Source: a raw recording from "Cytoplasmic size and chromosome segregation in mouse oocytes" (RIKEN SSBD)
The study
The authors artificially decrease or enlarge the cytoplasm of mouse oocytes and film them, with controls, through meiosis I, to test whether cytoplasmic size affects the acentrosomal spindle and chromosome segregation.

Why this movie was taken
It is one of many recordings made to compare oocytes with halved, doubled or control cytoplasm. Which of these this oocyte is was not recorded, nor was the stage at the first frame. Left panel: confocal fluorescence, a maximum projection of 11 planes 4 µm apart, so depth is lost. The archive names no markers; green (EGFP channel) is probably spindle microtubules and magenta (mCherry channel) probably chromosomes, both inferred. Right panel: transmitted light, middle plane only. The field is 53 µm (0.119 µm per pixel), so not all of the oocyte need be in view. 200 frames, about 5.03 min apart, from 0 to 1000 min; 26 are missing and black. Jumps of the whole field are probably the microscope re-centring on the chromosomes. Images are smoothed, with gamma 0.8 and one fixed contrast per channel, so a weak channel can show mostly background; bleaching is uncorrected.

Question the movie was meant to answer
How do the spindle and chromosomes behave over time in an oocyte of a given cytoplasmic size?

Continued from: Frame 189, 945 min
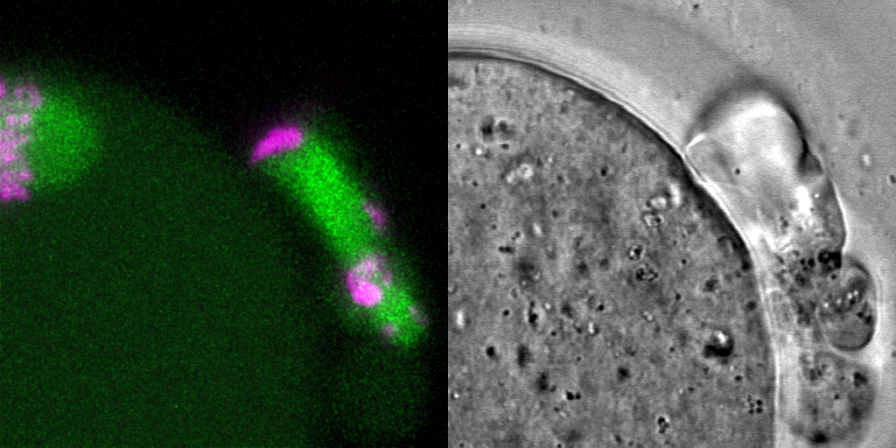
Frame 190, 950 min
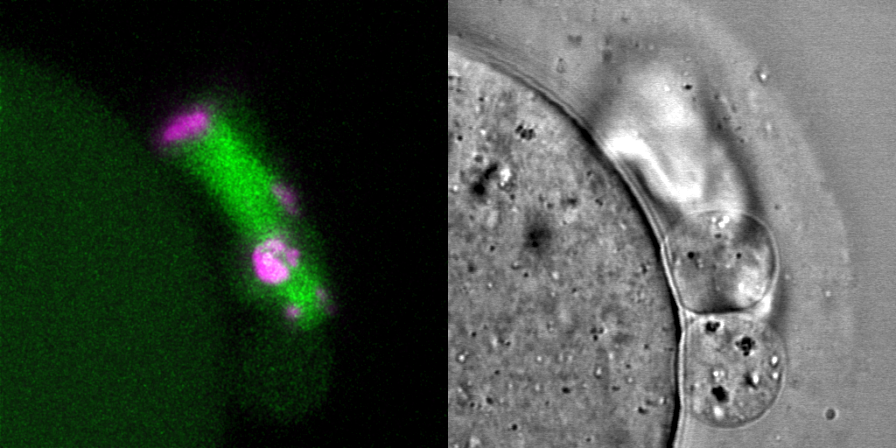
The polar body's overall organisation does not visibly change in these 5 minutes, but a new focal plane makes its compartments easier to read. The chromatin cap and dense lump remain about 19-20 µm apart, with the same strong microtubule-marker band between them. The new spindle has left the field, probably because the microscope re-centred on polar body chromatin, so this frame cannot test meiosis II arrest.

Two lobes, each about 12-13 µm across, now show sharp membranes. The band and dense lump overlap one of them, while the outermost lobe has only faint marker, much like oocyte cytoplasm, and no detectable chromatin. The strong signal ends near the boundary between these lobes, supporting fragmentation into compartments with different contents. The chromatin-free lobe could be the empty lobe that formed at anaphase I, which lay on the same side of the polar body, but it was not followed continuously.

The lump is compact but still irregular, with a notch and a paler gap. Degenerating chromatin or a small nucleus starting to form could look like this, and the marker cannot distinguish them.

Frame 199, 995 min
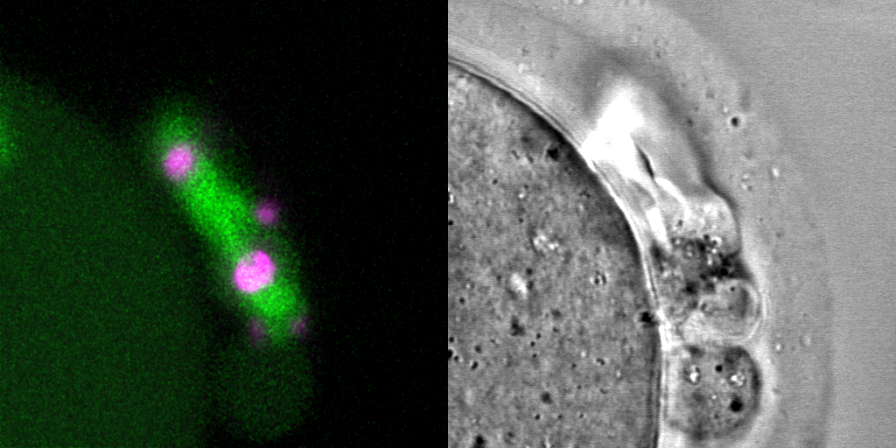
The first polar body's chromatin is rounding up into compact masses, which fits continued degeneration better than nuclei forming, since re-forming nuclei usually swell as their chromatin loosens. The cap shortens from about 6-7 µm to a 4-5 µm ball, mostly after 965 min, though turning end-on could contribute. The dense lump loses its notch and pale gap to become a nearly uniform sphere about 5 µm wide, covering about a fifth less area.

The two masses also draw closer, from about 19 to 16 µm apart, and the strong microtubule-marker band shortens with them but still shows no fibres. This suggests that the compartment is contracting, although tilt could shorten it. Its membranes look more folded, with a small vesicle beside dark granules, partly because focus differs; the pale outer lobe still lacks chromatin.

In the oocyte, marker signal reappears at the field edge from 965 min, probably the margin of the meiosis II spindle. Its chromosomes remain out of view, so continued arrest cannot be tested.

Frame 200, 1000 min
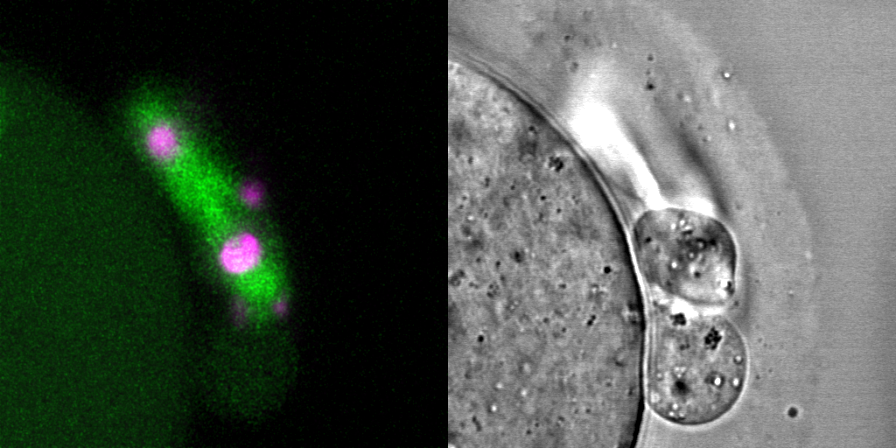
The first polar body does not measurably change in these 5 minutes: its two chromatin masses stay compact, about 16 µm apart, with the strong microtubule-marker band between them and no visible fibres. Nothing yet suggests that nuclei are forming, so degeneration remains the better reading.

The focal plane again cuts through two smooth, rounded lobes, each about 12-13 µm across, as at 950 min. The folded membranes I noted at 995 min were therefore mainly a focus effect. The lobe overlapping the dense lump has kept its size since 950 min, which weakens my idea that the whole compartment is contracting. The masses may have approached through shortening of the region around the former cap, which lies beyond this lobe, or through tilt. The outermost lobe still lacks detectable chromatin, and both lobes hold granules and vesicles.

The oocyte's cortex stays smooth beside them, without a visible bridge. Its meiosis II spindle is out of view, so the recording ends without testing continued arrest or revealing the oocyte's size class.

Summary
This mouse oocyte completes meiosis I and builds a meiosis II spindle, organising microtubules around chromosomes, probably without centrosomes. It begins with an intact germinal vesicle, which breaks down between 15 and 20 min. Microtubules appear among the chromosomes by 35-40 min and form a mass by 60 min, which sits off-centre by about 130 min. The bivalents stay outside it for hours, probably as a prometaphase belt partly seen end-on. A bipolar spindle is clear by 332-342 min, and the bivalents congress by 367-372 min. The spindle nears the cortex lying roughly parallel to it. Homologues separate at 407-417 min, presumably after APC/C activates separase, and the spindle swings nearly perpendicular. The cortex pinches off a polar body, and its furrow compacts the midzone by 437 min. Without visible decondensation, the oocyte's chromosomes enter a new spindle by 523-533 min. The ring at 578 min and side-on band at 889 min suggest alignment on a rocking, bipolar spindle. Sisters never visibly separate before the spindle leaves view after 945 min, consistent with arrest. Meanwhile the polar body's chromosomes scatter, then compact as it apparently fragments by 1000 min.

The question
The movie answers this partly. It shows spindle and chromosome behaviour well: prolonged prometaphase I, bipolarity (332-342 min), anaphase about 6.5 h after envelope breakdown (407-417 min) without visible laggards, and a bipolar meiosis II spindle (854-889 min). About 19 of 20 dyads were resolved at 643 min, arguing against gross missegregation.

It cannot by itself link this to cytoplasmic size. Where a good arc of cortex is in view, the oocyte's outline fits a circle about 70 µm across (range about 65-73 µm). Mouse oocytes are usually 70-80 µm [PMC4728387], so doubling should give about 88-100 µm and halving about 56-64 µm. Two recordings from the same day fit about 67 and 58 µm. A control-sized oocyte is therefore the likeliest reading and doubled cytoplasm is unlikely, but its treatment stays unconfirmed because oocyte size varies and flattening could bias the fit.

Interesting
1. After one division, the oocyte's chromosomes build an orderly spindle while the polar body's scatter (467-578 min) and later form compact masses at the ends of a bright, fibreless microtubule-marker band. The small cytoplasm may lack spindle-organising or cell-cycle factors. The difference is clear, its cause uncertain. Degeneration is favoured, but an abortive division happening while the polar body was out of view is possible; the two masses look unequal. Cyclin B and pole markers, or enlarging the polar body, could test this; caspase and lamin staining could distinguish degeneration from nuclear formation.

2. Central-spindle microtubules fade on the oocyte side by 503 min, while the polar body's array persists until about 513 min. Microtubule stability may differ locally across the neck. I am fairly confident of the timing difference, not the mechanism. Photoactivated tubulin could measure turnover on each side.

3. Anaphase I starts on a spindle parallel to the cortex, and at 417 min the cortex bulges on both sides of a notch as the spindle turns. One bulge becomes the polar body; the other stays as a lobe without detectable chromatin. This resembles the paired protrusions of anaphase II in activated eggs, where the losing protrusion collapses [PMC8448345]; here it persists through at least 568 min and may be the pale lobe at 1000 min. A simple bleb remains possible. Imaging actin, active Cdc42 and RhoA in full three-dimensional stacks could show whether the inner chromosomes raised it.

